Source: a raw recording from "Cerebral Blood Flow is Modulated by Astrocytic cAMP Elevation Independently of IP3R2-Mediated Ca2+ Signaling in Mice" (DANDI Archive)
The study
The authors ask whether raising cAMP in mouse cortical astrocytes changes vessel diameter, and whether that needs calcium release through the IP3 receptor IP3R2. cAMP is raised with bPAC, a bacterial enzyme that makes cAMP under blue light. Astrocyte cAMP, astrocyte calcium or labelled plasma is imaged.

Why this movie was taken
It is one of many recordings, not chosen for its content, and belongs to the control group compared with bPAC mice. Male C57BL/6j, 11 weeks, ketamine-xylazine anaesthesia; somatosensory cortex from above, one-photon macroscope. Left: red astrocyte calcium indicator, brighter when calcium rises; vessels are dark, single cells not resolved. Right: smoothed change from the first 14 s, mid-grey for none, black -20%, white +20%. A 25 ms blue pulse is expected at about 14 s, but is not stored or clearly visible here. The clip runs 0 to 89.4 s, 0.6 s per frame (3 raw frames averaged, from an excerpt of 450 of 1600). Blood volume, movement and bleaching also change brightness; motion and bleaching are uncorrected. Spatial scale not recorded; orientation may be rotated or mirrored.

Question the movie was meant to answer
In a control mouse, does the astrocyte calcium signal change after a brief blue-light pulse, and if so, when and where?

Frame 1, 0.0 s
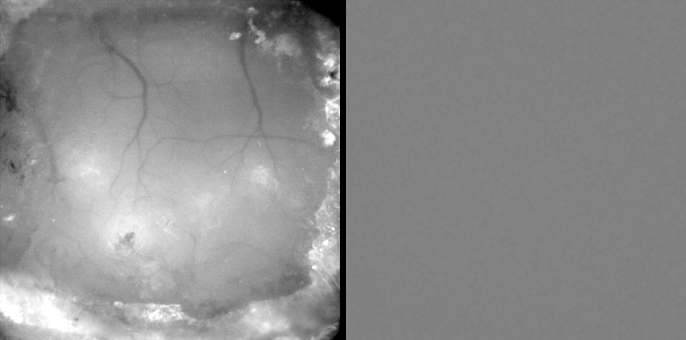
Astrocytes across the upper somatosensory cortex are at rest here, with their summed calcium close to its pre-pulse average: the change map is almost uniformly mid-grey, including the region over the branching pial vessels. One frame within the baseline window cannot rule out small or slow fluctuations.

Each pixel pools many astrocytes, whose fine processes mingle with synapses and whose endfeet wrap vessels. The surface vessels stand out as dark trees because blood absorbs light and carries no indicator. The brighter patches in the parenchyma probably reflect uneven indicator expression or illumination rather than higher calcium, since they have no counterpart in the change map.

In other work, astrocyte calcium rises largely when Gq-coupled receptors, such as those for noradrenaline, generate IP3 and open IP3R2 on the endoplasmic reticulum. Ketamine-xylazine dampens this drive, partly because xylazine quiets noradrenergic neurons, so little spontaneous activity is expected.

In bPAC mice, blue light would make cAMP inside astrocytes. This control presumably lacks that enzyme, so the pulse expected near 14 s tests whether light alone, or ongoing brain activity, alters the signal. Because absorption by blood also shapes the fluorescence, a later change in blood volume could mimic a calcium change.

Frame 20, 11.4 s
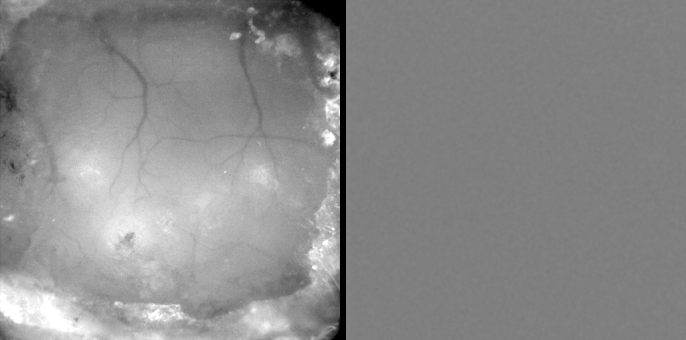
The cortical astrocytes stay quiet through the pre-pulse period: in the frames sampled up to 11.4 s, no patch, spreading wave or vessel-linked calcium change rises above the noise. This extends the resting state seen in the first frame and fits the low noradrenergic drive expected under ketamine-xylazine. Calcium events confined to single cells or fine processes could still be occurring, since each pixel averages over many of them.

The pial vessels keep the same course and apparent width, and leave no imprint on the change map, so there is no sign of a large shift in blood volume or tissue position. Any overall dimming is very faint and field-wide, closer to bleaching or a small haemodynamic drift than to coordinated calcium signalling. Because these frames help define the baseline, their average change is close to zero by construction; the informative point is how little they vary in time or space before the expected pulse.

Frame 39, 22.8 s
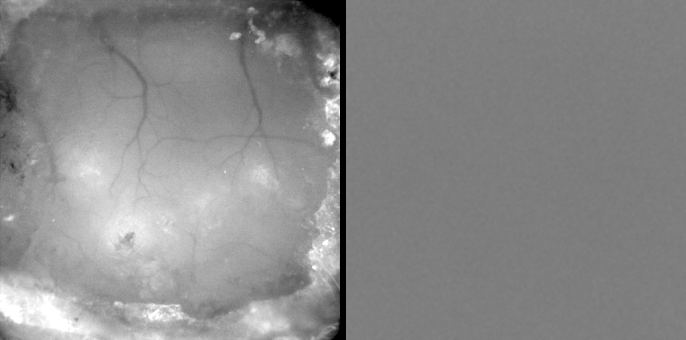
The astrocytes show no visible calcium response in the roughly 9 s after the expected blue pulse. From 15.0 to 22.8 s, no patch, wave or vessel-following rise emerges in the change map. In other work, IP3-driven astrocyte calcium rises usually develop within seconds of receptor activation, so a strong, widespread response would probably have begun by now. A slower or weaker one could still follow, and events in single cells would be averaged away. The silence is what one would expect if light alone, without bPAC to make cAMP, does little to these cells.

The signal is only very slightly below baseline across the whole field, perhaps by 1% or less, with no step at the expected pulse time. Bleaching or a small rise in light-absorbing blood could explain this as well as a calcium fall. The pial vessels keep their apparent width and leave no imprint on the map, so no large dilation is evident, though small calibre changes would not be resolved.

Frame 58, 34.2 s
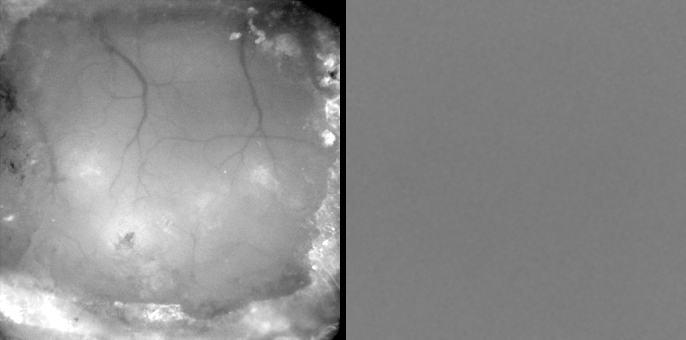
The astrocytes remain quiet to about 20 s after the expected pulse, with no patch, spreading wave or vessel-following calcium rise. This makes a delayed response, which the previous note left open, less likely at the scale of many pooled cells. It fits a cortex where the brief light does not engage the IP3 pathway and anaesthesia probably keeps noradrenergic drive low, though small or single-cell events would still be missed.

The pooled signal sags a little further, but not evenly: over central cortex it dips to about 1% below baseline near 30 s and is back to about 0.6% by 34 s. Because bleaching does not recover within seconds, this small wobble needs something reversible, such as fluctuating blood volume or illumination, or a slight, shared shift in resting calcium. The net loss beneath it is already about three times larger over central cortex than over the tissue bordering the window, and bleaching where the indicator is brightest could produce that.

The large pial vessels show no resolvable change in calibre. Only a tiny spot at the end of a short lateral vessel has dimmed slightly more than its surroundings, by about 0.2%, more likely local blood or tissue displacement than an astrocyte event.

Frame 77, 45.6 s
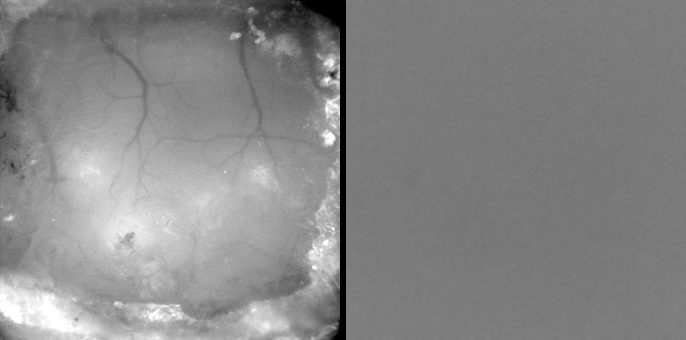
The astrocytes still show no visible calcium response about 31 s after the expected pulse: between 34.2 and 45.6 s, no patch, wave or vessel-following rise stands out from the noise. A delayed response shared by many cells now looks unlikely in this control, although single-cell or fine-process events would still be averaged away.

The pooled signal slips to roughly 1% below baseline over central cortex but only about half that over the tissue bordering the window. That difference argues against a simple lamp drift, which should dim everything in proportion. Loss from where the indicator glows most fits bleaching. A gradual fall in resting calcium or a small rise in capillary blood volume remains possible, because either would also dim the cortex most.

The large pial vessels keep their apparent calibre, so there is no sign of a large vascular response. The tiny dim spot at the end of the short lateral vessel persists, which points to a lasting local change there, in blood or tissue position, rather than noise.

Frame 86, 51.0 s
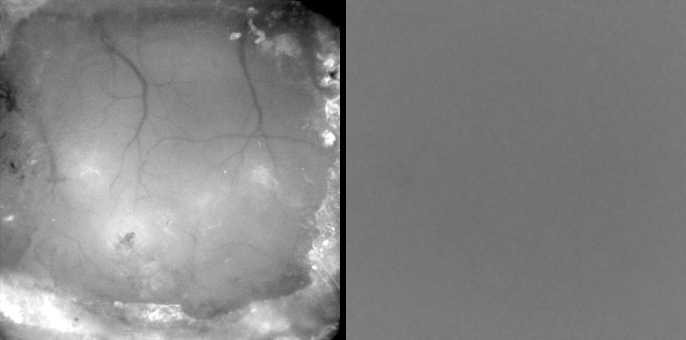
The astrocytes remain without a visible calcium rise about 37 s after the expected pulse, but the pooled signal now falls faster. Between about 46 and 51 s, central cortex drops from roughly 1.2% to 2% below baseline, at two to three times the rate before or after, and most of the loss comes within 2 s near 47 s. No patch, front or vessel-following pattern accompanies it.

Bleaching alone is a poor explanation for this step, because under steady light it should slow with time rather than speed up. The step is shared by the whole field, deeper over cortex (about 0.65%) than over bone at the window edge or the unlabelled corner (about 0.4%). The shared part suggests a change in illumination or in light scattered across the field. The extra loss over cortex could reflect a small rise in light-absorbing blood or a slight fall in resting astrocyte calcium, and this single signal cannot separate them. Coming more than 30 s after the expected pulse, the step is unlikely to be a direct response to it.

The large pial vessels keep their apparent calibre, so any blood change would lie mainly in smaller vessels.

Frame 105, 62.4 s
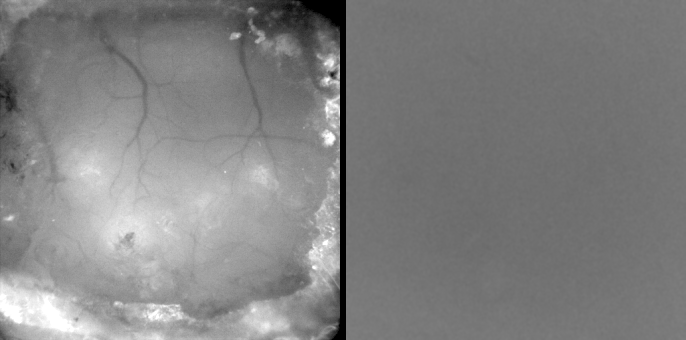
The astrocytes still show no visible calcium response about 48 s after the expected pulse: from 51.0 to 62.4 s, no patch, wave or vessel-following rise appears. That adds to the case that light alone does not recruit many of these cells together under ketamine-xylazine.

The faster loss of the previous seconds has ended: the pooled signal stays level until about 58 s, then resumes a slow slide, to roughly 2% below baseline across the field and 2.5% over central cortex. It does not rebound, so whatever caused the step was not a brief event that the tissue has recovered from. The loss is deepest where the indicator glows most, which fits bleaching for the slow part, with slowly rising capillary blood volume or falling resting calcium still possible.

The tiny dim spot at the end of the short lateral vessel persists, and a faint darkening now follows the stem of the thicker pial vessel. A little extra blood or slight tissue movement is likelier than an astrocyte event. The large pial vessels keep their apparent calibre.

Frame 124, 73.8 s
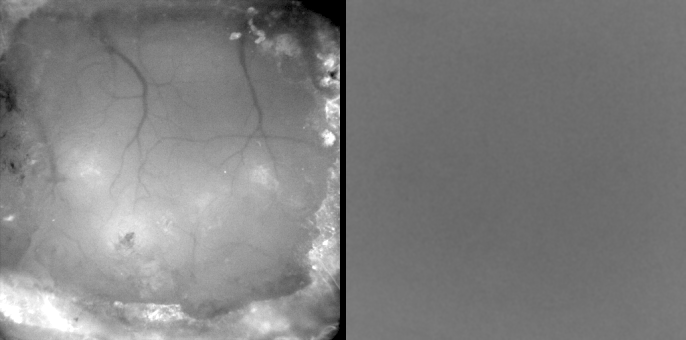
The astrocytes still show no visible calcium response about 60 s after the expected pulse: from 62.4 to 73.8 s, no patch, wave or vessel-following rise emerges. A full minute of silence makes even a slow, delayed response shared by many cells unlikely in this control, though activity in single cells or fine processes would still be averaged away.

The pooled signal slips to roughly 2–3% below baseline, about twice as deep over central cortex as over the bone at the window edge. The slide is uneven: it pauses and partly recovers around 67–68 s before falling again. Such reversals are too quick for bleaching, so blood volume, illumination or small shared shifts in resting calcium probably ride on a slower bleaching loss.

The darkening along the stem of the thicker pial vessel is faint, about 0.2–0.3% beyond its surroundings, but it persists when successive frames are combined. It lies mostly along one side of the vessel, so a very slight displacement or a widening of a few percent at most could explain it. It is a dimming, the opposite of an endfoot calcium rise. Apparent calibre is otherwise unchanged.

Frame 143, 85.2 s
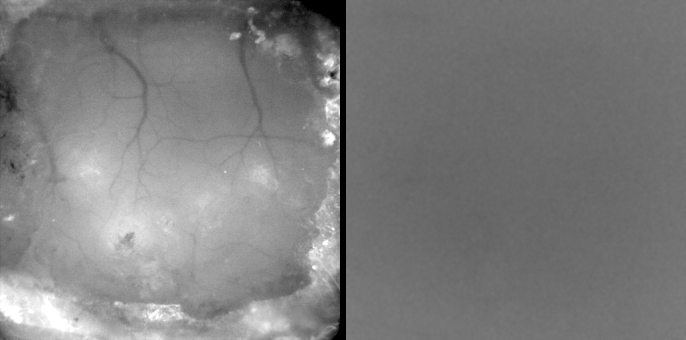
The astrocytes still show no visible calcium response about 71 s after the expected pulse: from 73.8 to 85.2 s, no patch, wave or vessel-following rise emerges. For this control, the answer so far is that brief light does not recruit many cortical astrocytes together under ketamine-xylazine, although single-cell or fine-process events would be averaged away.

The pooled signal slips to roughly 3% below baseline, about 3.5% over central cortex and half that over the bone at the window edge. It is not a steady slide: the signal lifts by a few tenths of a percent near 75 s, across one side of the field, and falls back within about 2 s. So broad a wobble, without a focus or front, is likelier to be illumination, movement or blood than a calcium event. The slow loss beneath it fits bleaching, with rising capillary blood volume or falling resting calcium as possible contributors.

The dim spot by the short lateral vessel and the faint dark trace along the stem of the thicker vessel both persist, consistent with slight local blood change or tissue displacement. The large pial vessels keep their apparent calibre to within a few percent.

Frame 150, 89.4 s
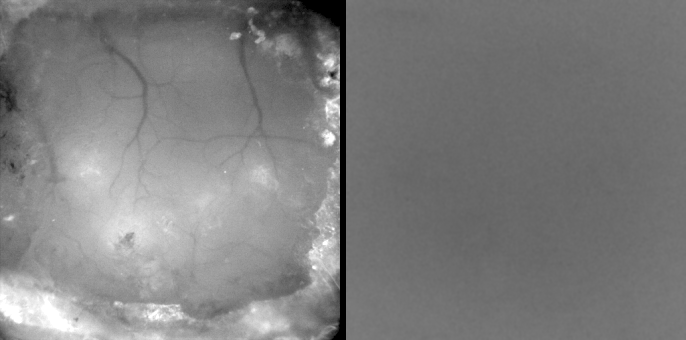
The astrocytes end the clip as they began it, with no visible calcium response: from 85.2 to 89.4 s, about 75 s after the expected pulse, no patch, wave or vessel-following rise emerges. Over these last seconds the pooled signal holds near 3% below baseline, about 3.5% over the central cortex, and any further change is within the flicker between frames.

For this control, the answer is no detectable calcium rise shared by many cells, either promptly or after a delay. The slow loss is probably mostly bleaching, but its faster step near 47 s and its small reversals are not. A small haemodynamic or resting-calcium contribution cannot be excluded, nor can single-cell events. Because the pulse is not visible, its delivery is assumed, and one recording cannot show that blue light never affects these cells.

The tiny spot by the short lateral vessel is hard to see in the final frame alone but still sits about 0.3% below its surroundings, so the local change there, in blood or tissue position, has lasted. The large pial vessels keep their apparent calibre.

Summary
Cortical astrocytes wrap vessels with their endfeet and mingle with synapses. Their calcium rises largely when receptors such as those for noradrenaline drive IP3-dependent release, an input that ketamine-xylazine probably dampens. Here each pixel pools many astrocytes, and overlying blood also shapes the signal.

From 0 to about 14 s the astrocytes were quiet, with a nearly uniform change map. After the expected pulse, no patch, wave or vessel-following rise appeared through 89.4 s. The pooled signal instead fell unevenly: about 0.4% below baseline over central cortex at 22.8 s, 1.2% at 45.6 s, 2% at 51.0 s and 3.5% at 89.4 s, about twice the loss at the bony window edge. There was no step at the expected pulse time, but the fall quickened between about 46 and 51 s, and small partial recoveries came near 34, 67 and 75 s. Bleaching probably explains much of the slow loss, but not the late step or the reversals. The large pial vessels kept their apparent calibre to within a few percent.

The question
In this control mouse, the astrocytes showed no detectable calcium rise shared by many cells, either promptly or over about 75 s after the expected pulse. The frame at 22.8 s argues against a prompt response, and those at 51.0, 73.8 and 89.4 s against a delayed one. The view can reveal such a response: in a bPAC recording from the same dataset, the same kind of pulse is followed by a rise of about 11% over central cortex, peaking roughly 9 s later. Three other anaesthetised controls only drift downward, by about 3% in two and 8% in one.

The movie answers the question partly. Pulse delivery is assumed, and single-cell or fine-process events would be averaged away. A small calcium fall cannot be separated from bleaching or blood volume.

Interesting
First, the step near 47 s is shared by the whole field but deeper over cortex, about 0.65% against 0.4% over bone. Part is probably illumination; the rest could be blood volume or resting calcium. In other work, light alone relaxes arteriolar muscle and raises flow in naive mice without exciting astrocytes (PMC5290324), but a step over 30 s after the pulse fits that poorly. Confidence is moderate for the step, low for a biological cause. Simultaneous reflectance imaging and a no-pulse recording would separate these.

Second, a small dark speckled patch sits within the brightest parenchyma, with other bright patches nearby, all from the first frame. If a virus delivered the indicator, these could be injection sites, the dark one with old bleeding, where reactive astrocytes might signal differently. This is a guess. Histology for indicator, GFAP and iron would test it.

Third, faint dimming persists at the end of the short lateral vessel (from about 20 s) and grows along the stem of the thicker pial vessel and the window margin beside it. It could mean local filling with blood or slight tissue movement. Confidence is high that it persists, low for the cause. Motion correction with labelled plasma would test it.

